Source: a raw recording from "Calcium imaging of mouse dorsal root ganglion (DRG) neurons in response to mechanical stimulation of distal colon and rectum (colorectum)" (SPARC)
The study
The authors image dorsal root ganglia (DRG) ex vivo, still connected to the mouse colorectum, while applying distension, mucosal shear or chemicals to the gut, to characterise colorectal sensory neurons and map where they lie.

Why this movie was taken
It is one of many recordings across ganglia, mice and stimuli; it was not picked for what it shows and may be uneventful. T12 ganglion, mouse 20201009, saline group. The file name indicates graded distension (steps from 15 to 60 mmHg); onset times are not recorded. VGLUT2 sensory neurons express GCaMP6f (brighter when calcium rises); widefield. Only a small share of a ganglion's neurons serve the colon. Left: fluorescence, reduced in size. Right: same field, aligned, each spot's rise over baseline relative to its surroundings (black none, white 6%), lightly smoothed; it hides field-wide changes, and focus shifts, movement or debris can light it up. Rings or crescents during shifts are probably dust. 175 frames, one kept in 7 of 1225, so brief events can be missed. No time stamps or scale; complete recordings in this series last about 30 to 35 s.

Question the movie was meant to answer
Do any neurons in this ganglion change their calcium signal during colorectal distension, and if so, where and when?

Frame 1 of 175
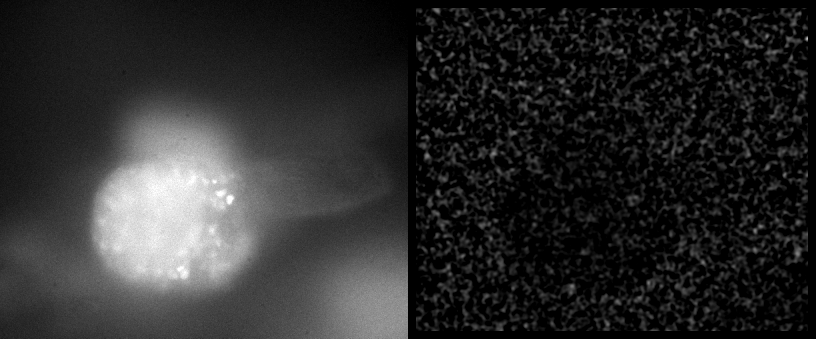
The T12 dorsal root ganglion is a packed cluster of sensory cell bodies, each with one axon that splits toward the periphery and the spinal cord. Here it forms the bright rounded mass, with a faint band, probably its nerve or root, leaving one side. A few of its neurons are expected to reach the colorectum through the splanchnic pathway. When distension stretches the gut wall, mechanically gated channels in their endings depolarise and trigger spikes. Spikes that invade the soma open voltage-gated calcium channels, and GCaMP6f in the VGLUT2 neurons brightens, then fades more slowly as calcium is pumped out. The graded pressure steps could therefore separate low- from high-threshold afferents.

Most of the ganglion looks quiet. Several somata along one flank and the lower edge stand out, but a single image cannot tell whether they hold more indicator, have higher resting calcium, are damaged or simply lie in better focus; the very brightest also sit at the top of the display range. Brightness alone does not make them colonic. The rise-over-baseline view shows mostly scattered grain, weaker over the bright ganglion, where photon noise is proportionally smaller. One compact spot on the ganglion's lowermost edge, beside the bright somata, stands out more than almost any other point in the tissue and could be a neuron already above its resting calcium. A faint patch at the brightest flank cells barely exceeds the grain.

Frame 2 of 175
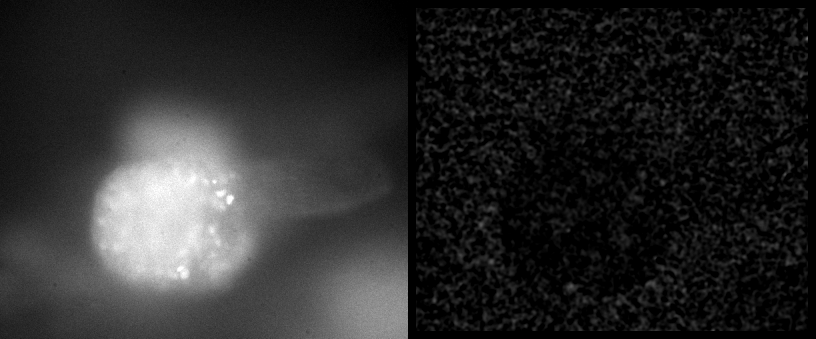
One neuron on the ganglion's lowermost edge, beside the bright somata, may have elevated calcium; the others show no detectable rise. Its compact, soma-sized spot stays in exactly the same place in both frames and is slightly weaker in the second, as expected if the recording opened just after a spike or short burst and GCaMP6f is now fading. Two frames cannot exclude dust or a slight focus change.

If this recording has the usual length for the series, kept frames are about 0.2 s apart. Somatic GCaMP6f signals usually outlast that, because calcium clearance and indicator unbinding are slow, so a real transient should carry over from one frame to the next, as this spot does. The faint patch at the brightest flank cells does not clearly persist, which favours noise over firing.

The grain weakens across tissue and background alike, so that change is not neuronal. The silence elsewhere fits an unstretched gut, or simply few colonic afferents here.

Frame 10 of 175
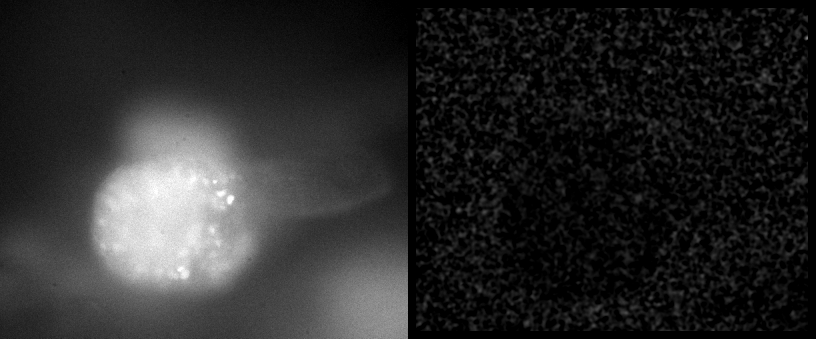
The lowermost-edge neuron returns to rest while the other neurons stay quiet for roughly another 1.5 s, assuming the usual recording length. Its spot fades steadily and is gone by frame 5. A monotonic loss within about 0.8 s from one soma-sized place is what GCaMP6f decay after one or a few spikes would look like, so this was probably the tail of a transient already under way when recording began, and not noise.

The bright somata along the flank and lower edge show no comparable fading. If they too had been caught after a burst, their signal should have dropped as calcium was pumped out, so a lot of indicator, stably raised resting calcium or damage is more likely, although the brightest are at the display limit and slow sustained firing could hold a plateau.

From about frame 8 the whole ganglion moves by a small fraction of a cell diameter and stays displaced. Gut filling could tug the attached nerve in this way, but no neuron answers it yet.

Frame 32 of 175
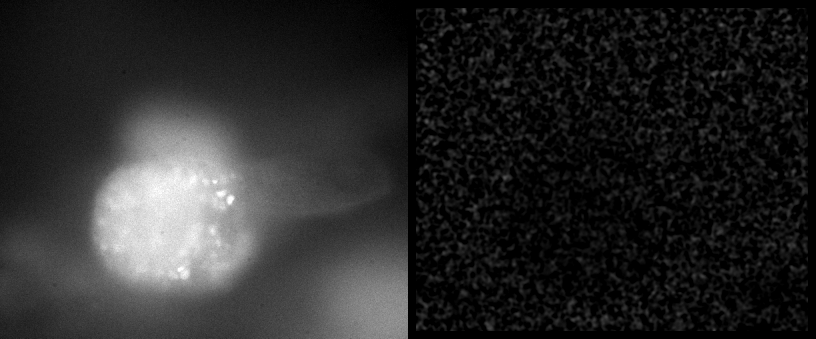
Most of the ganglion's neurons stay quiet for about another 4 s, assuming the usual recording length, but the lowermost-edge neuron probably fires once more. A weak rise of about 2% appears at frame 22, peaks at 23 and is gone by 26, in the same place as the signal that faded at the start. A rise within one or two kept frames and a loss in under a second fit a single spike or a very short train. In lumbosacral ganglia prepared this way, GCaMP6f follows individual action potentials at rates up to 4 Hz (PMC6513768).

The ganglion meanwhile stays displaced from frame 8 and begins to return at frame 33, just after this stretch. If a step of gut filling is pulling on the attached nerve, this is probably the first and lowest pressure. No neuron responds at its start, and the edge neuron's transient comes almost 3 s later, so nothing ties that spike to stretch.

The faint point at the brightest flank cell flickers without persisting, as a sharp, very bright soma would when tissue moves slightly. The other bright somata show no rise, though a constant plateau would be absorbed into the baseline.

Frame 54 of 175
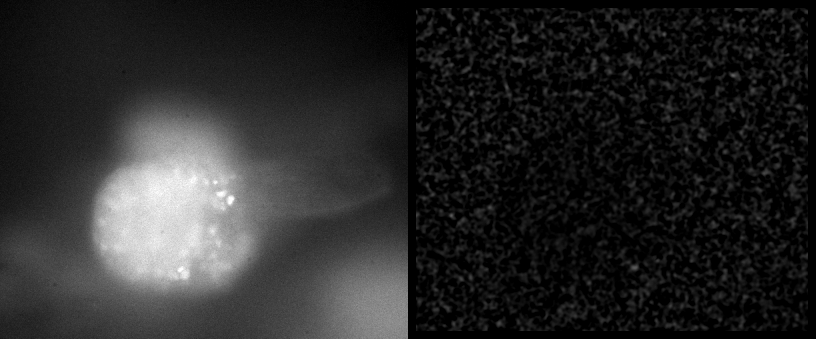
One neuron near the ganglion's lower margin, on the bright-flank side, probably starts to fire soon after a second movement of the whole ganglion. The tissue returns to its starting position at frame 33, then from frames 41 to 42 is displaced again, further than the first time. If gut filling is tugging on the nerve, this is a second, stronger pressure step. The lower-margin neuron's compact rise begins at frames 44 to 45, about half a second later, and grows through frame 54. It builds gradually instead of jumping with the tissue, which favours calcium entry over a focus change.

The lowermost-edge neuron gives two more brief transients, a faint one near frame 41 and a clear one at 52. The first comes before or at the movement, so that cell seems to follow its own schedule.

Inside the ganglion near the flank cells, another weak soma-sized rise begins around frame 37, peaks near 42 and fades by 47. A short burst could do this, but it starts while the tissue is back at rest, so it cannot be counted as a response to the new step. The remaining neurons give no detectable signal.

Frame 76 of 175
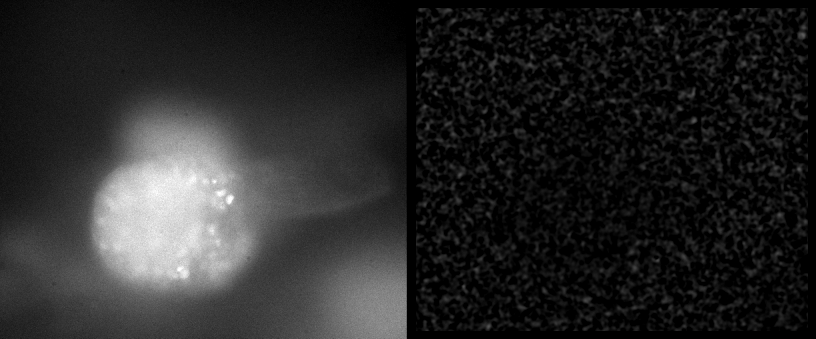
The lower-margin neuron keeps firing and reaches its strongest calcium signal so far, just after the tissue relaxes. Its compact rise, already present at frame 54, climbs with ripples to a peak of about 3 to 4% at frames 69 to 70, then falls to less than half by frame 76 without being lost. Repeated spiking probably kept calcium entering as fast as it was pumped out. The ganglion moves back to its starting position at frame 65, so the signal outlasts the displacement by several frames; a focus artefact should have ended with it. A drifting particle is not excluded, but the soma-sized spot stays in place throughout.

A distension-sensitive colonic afferent would fit, since firing began just after the second movement and runs through it. The peak after release is less expected of a simple stretch detector, unless gut tone or contraction, or calcium summation in the soma, prolongs the response.

The lowermost-edge neuron also fires, with brief transients at frames 66 and 73, both while the tissue is at rest or just starting to move again. A third displacement begins at frames 73 to 74.

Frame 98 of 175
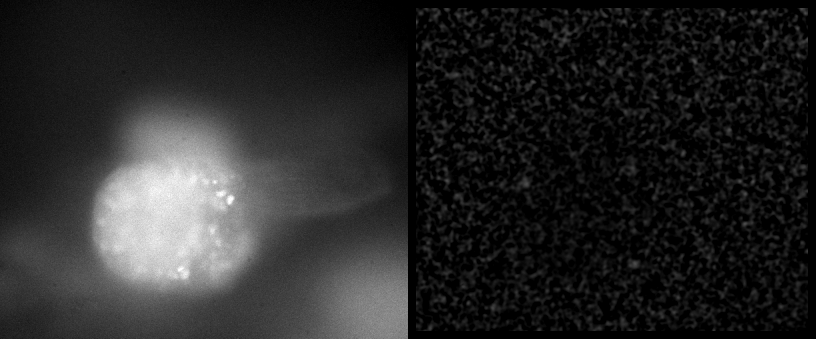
One neuron at the ganglion's upper margin, just above the bright flank cells, now gives the clearest calcium rise so far. Its soma-sized signal appears at frames 82 to 83, holds a lower plateau to about 87, jumps to a peak of about 5% at 91 to 92, and is nearly gone by 98, about 3 s in all if the recording has the usual length. Two stages of build-up followed by decay fit two spike bursts. The ganglion has been displaced since frames 73 to 74, probably by a third pressure step, so the cell joins about 1.6 s into it and is fading before the tissue returns at 98. A higher-threshold, adapting afferent would fit.

A weaker, broader rise on the ganglion's opposite side begins at frame 88 and lasts to 98, probably from a deeper, blurred soma. Its overlap with the upper-margin neuron suits a shared drive, though chance remains possible.

The lower-margin neuron decays to near baseline by frames 82 to 83 despite the displacement, so it does not simply follow tissue position, then rises again from frame 94. The lowermost-edge neuron fires three brief transients at frames 81, 89 and 97, a regular 1.5 s apart, which looks more like rhythmic ongoing firing than a response to this step.

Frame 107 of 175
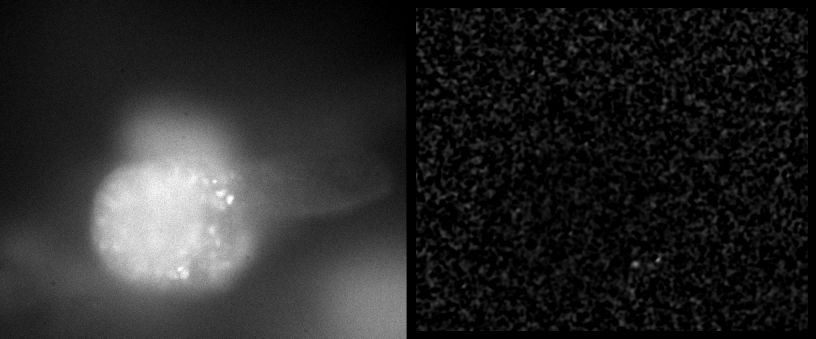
The lower-margin neuron completes a second bout and starts a third as the ganglion is displaced again. The second, rising since frame 94, has two small peaks at 96 and 100 and is lost by 104 to 105. That is about 2 s if the recording has the usual length, so it was probably a few spikes, with GCaMP6f decaying as calcium was cleared. It straddles the tissue's return at frame 98, so it cannot be assigned to held pressure or to its release.

At frame 106 the whole ganglion shifts for the fourth time, probably as a further pressure step begins, and the lower-margin soma brightens with it at 106 to 107. Because both happen together, the rise must outlast or depart from the shift before it counts. The sharp point beside it at the ganglion's edge lights up whenever the tissue is displaced, so it is most likely dust on the optics and no neuron.

The upper-margin neuron is back to baseline by frame 101. The broad source opposite flickers faintly again near 103 to 104, as does a point in the ganglion's interior. The lowermost-edge neuron, regular until now, stays silent.

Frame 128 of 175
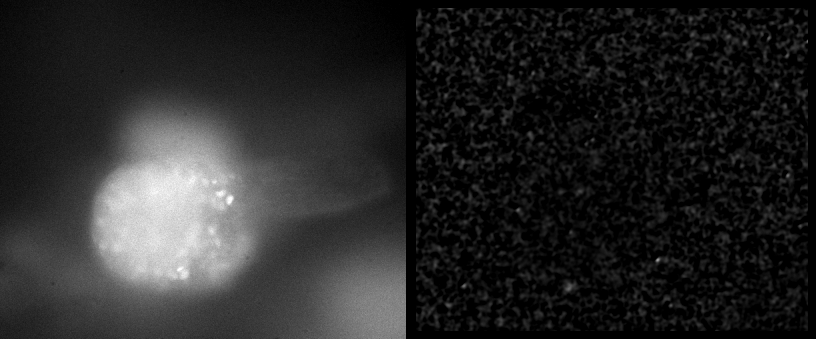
Three neurons are active during the largest displacement of the ganglion so far, which holds from frame 106 and is probably the highest pressure yet. The lower-margin neuron's third rise was real: it peaks near frame 110 at about 4%, gives a second, smaller peak at 115 and fades to near baseline by 122 while the tissue is still displaced, as an adapting response would.

A neuron in the ganglion's interior, broad and probably out of focus, rises from frames 111 to 112 and stays partly raised, with maxima near 116 and 124 and dips near 118 and 121. Repeated spiking at a low rate would keep its calcium from clearing fully. It began about 1 s after the shift, so recruitment by strong stretch would fit.

The lowermost-edge neuron resumes, with brief transients at frames 112, 118, 121 and 128. It also fired while the tissue was at rest, so its return is weak evidence for stretch. Because the three somata follow different time courses, one focus shift cannot explain them.

The sharp point beside the lower-margin neuron, and similar points elsewhere, stay lit for as long as the tissue is displaced and are dust.

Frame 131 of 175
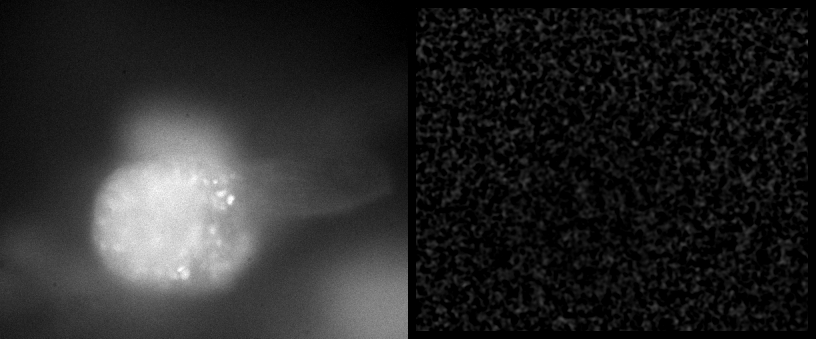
The ganglion settles back as the tissue displacement ends, and the two active neurons weaken one after the other. The lowermost-edge neuron, which peaked at frame 128, is fading at 129 and lost by 131, a brief transient as expected of one or a few spikes. The interior neuron holds its modest rise to frame 130 and drops at 131 without quite reaching the grain, so its calcium is probably still slightly raised. The whole stretch is about 0.6 s if the recording has the usual length.

The field moves back between frames 130 and 131, and the sharp points on and off the tissue vanish with it, as expected of dust revealed by displacement. If gut filling was pulling on the nerve, this marks the release of the step that began at frame 106. The edge neuron dims before the movement, so its decay is not caused by it. The interior neuron's drop coincides with it and could be either falling calcium or a slight change of position.

A stretch-driven afferent should quieten after release, so whether the interior neuron stays down is the next test.

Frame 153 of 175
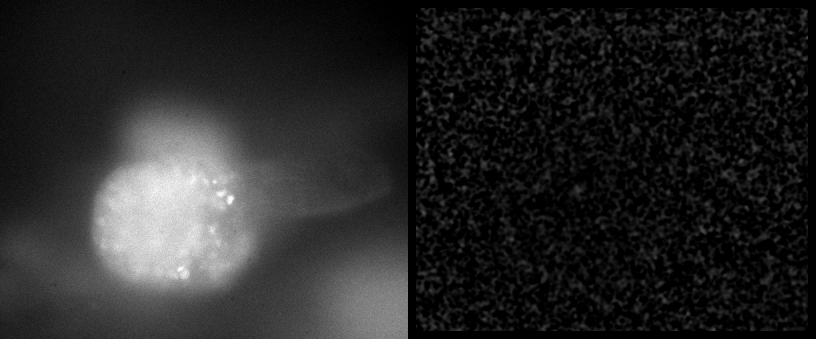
Two neurons keep firing although the tissue has stopped moving. In the ganglion's interior, the cell that dropped at frame 131 rises again from about 135, stays raised with its maximum near 144, and is weakening by 148 to 153. That is about 3 s if the recording has the usual length, so low-rate repeated spiking is probably holding calcium up. The ganglion has lain close to its starting position since frame 131, so a focus shift no longer explains the signal. If the gut was released then, this is firing that outlasts the stimulus, perhaps from slow recovery of gut tone or a contraction, or activity unrelated to stretch.

The lowermost-edge neuron gives two brief transients, at frames 141 and 146, and a third is rising at 153. Their overlap with the interior neuron is weak evidence of a common drive, because this cell has fired repeatedly with the tissue displaced and at rest, so coincidences are expected. The pattern fits ongoing, roughly rhythmic firing better than recruitment.

The lower-margin and upper-margin neurons give no clear response, as expected if their earlier activity needed stretch.

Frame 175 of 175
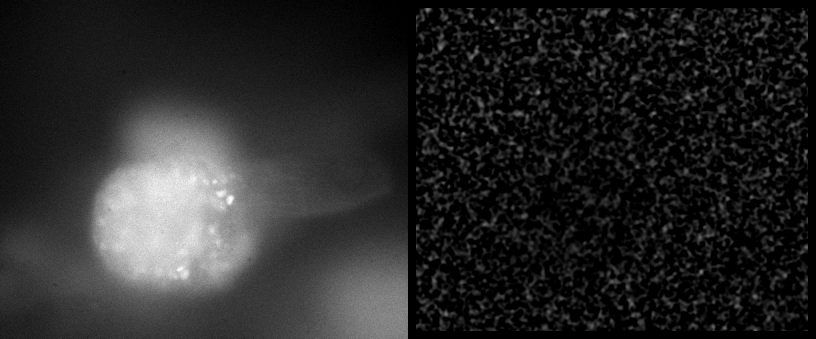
One neuron, the cell on the lowermost edge beside the bright somata, fires three more brief transients before the recording ends. Its soma-sized rise peaks at frames 155, 163 and 170 to 171, with calcium falling close to baseline between them and gone again by 174. The peaks are 7 to 8 kept frames apart, about 1.4 s if the recording has the usual length. The tissue has been nearly still throughout, so this near-regular firing needs no stretch; it looks like ongoing activity, arising either in the soma or at a receptor ending.

The interior neuron's rise has sunk to a weak residue by frames 156 to 157, with a faint bump near 170, so its long bout is essentially over. The upper-margin and lower-margin neurons stay quiet. A weak patch by the bright flank at 157 does not last. The stronger grain at 175 covers tissue and background alike, so it could hide a small rise.

The edge neuron's return without the interior one weakens the idea of a common drive behind their earlier overlap. Neurons that fired around the ganglion's displacements are now silent, while the one that ignored them continues, which separates probable stretch responses from spontaneous firing. No cell can be called colonic with certainty.

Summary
VGLUT2 sensory neurons in this T12 ganglion carry GCaMP6f. Spikes reaching a soma open calcium channels, the indicator brightens, and it fades as calcium is cleared. Times assume a recording of about 33 s.

The whole ganglion is displaced four times, at about frames 8–32, 41–64, 74–97 and 106–130 (1.5–6, 8–12, 14–18 and 20–24.5 s), with the effect growing each time. A second recording of the same ganglion at another depth shows the same four episodes at the same times. They are most simply read as the four pressure steps tugging the attached nerve, though no pressure record confirms this.

A lowermost-edge neuron is active from frame 1, with about 18 brief transients of 2–3%, first 11–22 frames apart and later often 7–9 (about 1.5 s). A lower-margin neuron fires from frame 44, peaks at 69–70 and fades by 82, then again at 94–104 and 106–122. An upper-margin neuron gives the clearest rise, about 5%, at 82–99, overlapped by a broad source opposite at 88–99. An interior neuron is raised from 111 to about 155.

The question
Probably yes, for a few neurons. No cell starts at the first, smallest displacement. The lower-margin neuron starts about 0.5 s after the second and again at the fourth; the upper-margin neuron and the broad source join during the third, and the interior neuron during the fourth. Their time courses differ from the movement itself, which argues against artefact. In splanchnic pathways many afferents need noxious distension (PMC6288476), so late recruitment would fit.

The link is inferred. The lower-margin neuron peaks after the second displacement ends, and the interior one keeps firing after the fourth. The edge neuron is not a distension response: 10 of its 18 transients fall in displaced periods, which fill 56% of the recording, as chance predicts. No cell can be identified as colonic.

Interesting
1. The edge neuron fires alone and nearly regularly, with brief, similar transients. In this kind of preparation GCaMP6f resolves single action potentials up to 4 Hz (PMC6513768), so each may be one or a few spikes. Confidence in the firing is high, in its origin low. It could be a pacemaker-like soma after dissection or an active ending. Record without distension and block conduction between gut and ganglion.

2. Two cells stay active after the tissue returns: the lower-margin neuron beyond frame 65 and the interior neuron beyond 131. Slow recovery of gut tone, a contraction or intrinsic afterdischarge could do this. A cell at the interior position also outlasts the displacement in the second recording, so confidence in the lag is moderate, in the cause low. Record pressure and gut movement with the imaging.

3. The brightest flank and lower-edge somata never clearly respond, while dimmer neighbours do. They may be overloaded with indicator, damaged or serving other tissues, and the very brightest are at the display limit. Nerve stimulation would show whether they can respond, and a viability dye would test for damage.

